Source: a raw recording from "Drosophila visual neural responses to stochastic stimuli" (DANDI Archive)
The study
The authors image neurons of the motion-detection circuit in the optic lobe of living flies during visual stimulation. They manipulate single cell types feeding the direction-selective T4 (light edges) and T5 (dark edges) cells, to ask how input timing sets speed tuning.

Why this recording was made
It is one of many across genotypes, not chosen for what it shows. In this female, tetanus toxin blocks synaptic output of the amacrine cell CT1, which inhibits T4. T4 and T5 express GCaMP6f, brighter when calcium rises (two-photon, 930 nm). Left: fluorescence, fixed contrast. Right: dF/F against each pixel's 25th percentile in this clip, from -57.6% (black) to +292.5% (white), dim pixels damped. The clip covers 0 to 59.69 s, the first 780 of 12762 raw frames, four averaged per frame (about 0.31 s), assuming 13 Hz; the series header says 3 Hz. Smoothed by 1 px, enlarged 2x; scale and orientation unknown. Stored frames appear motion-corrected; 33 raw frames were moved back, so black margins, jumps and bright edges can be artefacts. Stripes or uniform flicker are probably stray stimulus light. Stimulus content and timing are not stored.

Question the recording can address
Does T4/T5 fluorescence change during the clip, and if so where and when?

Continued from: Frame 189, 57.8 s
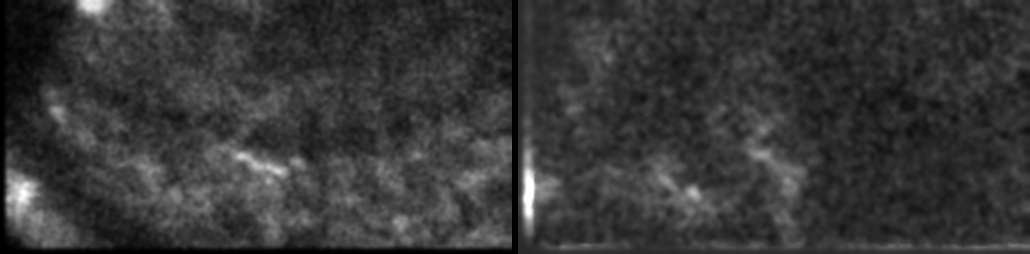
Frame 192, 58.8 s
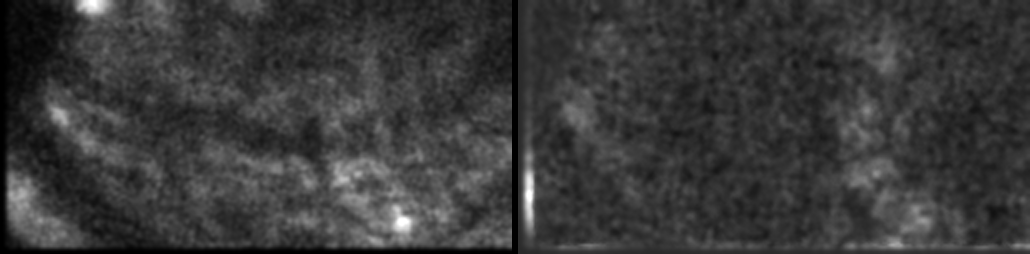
The lower-band processes that rose at 57.5 to 57.8 s are clearing their calcium, and T4 or T5 processes further along now probably take it up. The slanting process and the group nearer the separate neuropil hold their level at 58.2 s, fall by half at 58.5 s and are near baseline by 58.8 s, a pace that fits extrusion and GCaMP6f unbinding. The separate neuropil peaks at 58.2 s, about half above baseline, and is falling by 58.5 s, completing its third bout.

By 58.8 s, signal has appeared within about one frame in patches running from the upper band across the gap to the lower band's outer edge, where a compact spot reaches a dF/F near 0.85. The lower band's end nearest the neuropil also brightens again. Patches aligned across the bands could be cells in different layers sharing a retinotopic position.

The main activity has thus jumped about a third of the field's width along the band, away from the neuropil, within 0.6 s. A moving edge reaching another retinotopic position could do this, but there is no continuous sweep between the two sites and the neuropil end is active too, so separate local inputs fit as well. Lost CT1 inhibition remains untested.

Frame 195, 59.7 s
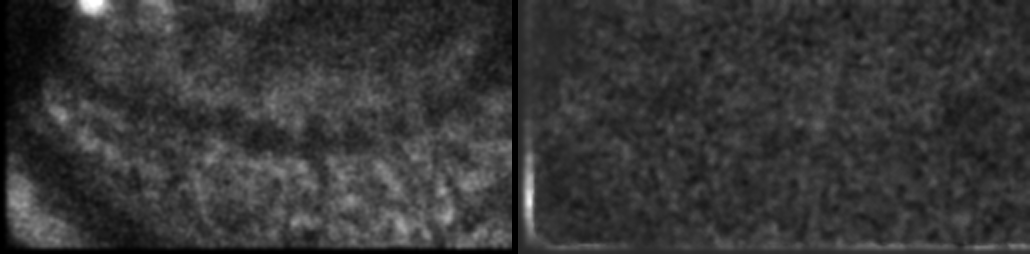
T4 or T5 cells in the aligned patches hold raised calcium for about one more frame and then clear it, ending the clip near rest. At 59.1 s their signal still runs from the upper band across the gap to the lower band's outer edge, with the upper-band part still rising while the outer-edge spot has begun to dim. By 59.4 s only faint spots remain, and by 59.7 s dF/F is nearly flat. The neuropil-side end of the lower band fades sooner, already halved at 59.1 s, so the two groups probably had separate inputs.

The compact spot at the outer edge dims while its neighbours keep their layout, which favours calcium clearance over lost focus. It loses about half its signal between 59.1 and 59.4 s, which is within reach of GCaMP6f once calcium entry stops.

The patches fade together and do not advance along the band, which gives no further support to a moving edge. Across the clip, fluorescence changes are mostly local and brief, and the strongest bouts of the separate neuropil return about every 25 s. Without stimulus content and a matched control they cannot reveal what CT1 inhibition normally does.

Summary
T4 and T5 compare delayed excitation and inhibition from neighbouring points in space, so they respond to edges moving in a preferred direction. Tetanus toxin blocks CT1's release here, while other inhibitory inputs, mainly onto T4, should remain. GCaMP6f outlines two neuropil bands, probably lobula plate layers holding T4/T5 terminals, and part of a separate neuropil.

The neuropil alternated between rest and bouts in which small groups of processes brightened in turn. The separate neuropil peaked at 8.6, 33.8 and 58.2 s. In the first bout, a cluster in the upper band jumped at 12.6 s, halved by 13.8 s and recovered briefly at 14.5 s, while the far end stayed raised from 13.5 to 18.5 s with dips. The upper band as a whole was a quarter to 45% above rest from about 11 to 18.5 s. Later events were mid-band terminals at 27.7 s, a lower-band spot at 29.8 s, an arbor and several other sites at 33.2 to 34.8 s, the lower band's neuropil-side end at 42.8 s, upper-band groups from 49.2 to 52.9 s, and processes in both bands from 57.5 to 59.1 s. Brain displacement dominated from 37.5 to 40.0 s. If the series header's 3 Hz is correct, all durations are about four times longer.

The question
Yes: fluorescence changes, mostly locally and for about a second or less, on one broad rise from about 9 to 19 s. The clearest cases are the upper-band cluster at 12.6 to 13.2 s, the lower-band processes at 57.5 to 58.2 s and the aligned patches at 58.8 to 59.1 s, which brightened and dimmed in place. The far end's rise around 37.8 s survives alignment of the displaced tissue, but the rest of that contrast is movement. Depth changes cannot be excluded for any single event. However, five other flies, two with CT1 silenced, two with other manipulations and one labelled as a genetic control, were also most active near 9 to 12, 34 and 58 to 59 s, a match closer than any of 5000 random shifts of their traces. Movement would not coincide across flies, so much of the activity is probably driven by a shared stimulus. Its content is not stored. The control also shows brief local rises, so they are not specific to losing CT1. One control in a different plane cannot show what CT1 inhibition changes.

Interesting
1. The separate neuropil's bouts return about every 25 s, as a repeating stimulus would make them. Confidence is moderate to high for shared timing and low for what the cells were seeing. Aligning the trace to the stimulus would settle it.

2. Some signals run across the bands (27.7, 57.8 and 58.8 s). They could be one cell's axon and terminal, or cells in different layers viewing the same place. Confidence is moderate for the geometry and low for the cause. Sparse labelling with local edges in four directions would test it.

3. The same sites are active repeatedly, but not all on the same schedule: the lower band's neuropil-side end rose at 23.4, 33.5, 42.8, 57.5 and 58.8 s. Cells with different preferred directions or edge polarity could answer different parts of a stimulus cycle. Confidence is low to moderate. Repeating known stimuli would show it.

4. Durations differ: the cluster halved within a second, while the far end stayed strongly raised for about three. Sustained drive, weak inhibition or slow focus drift could explain this. Confidence is low. Volumetric imaging of flies with and without CT1 output, using matched stimuli, would test it.

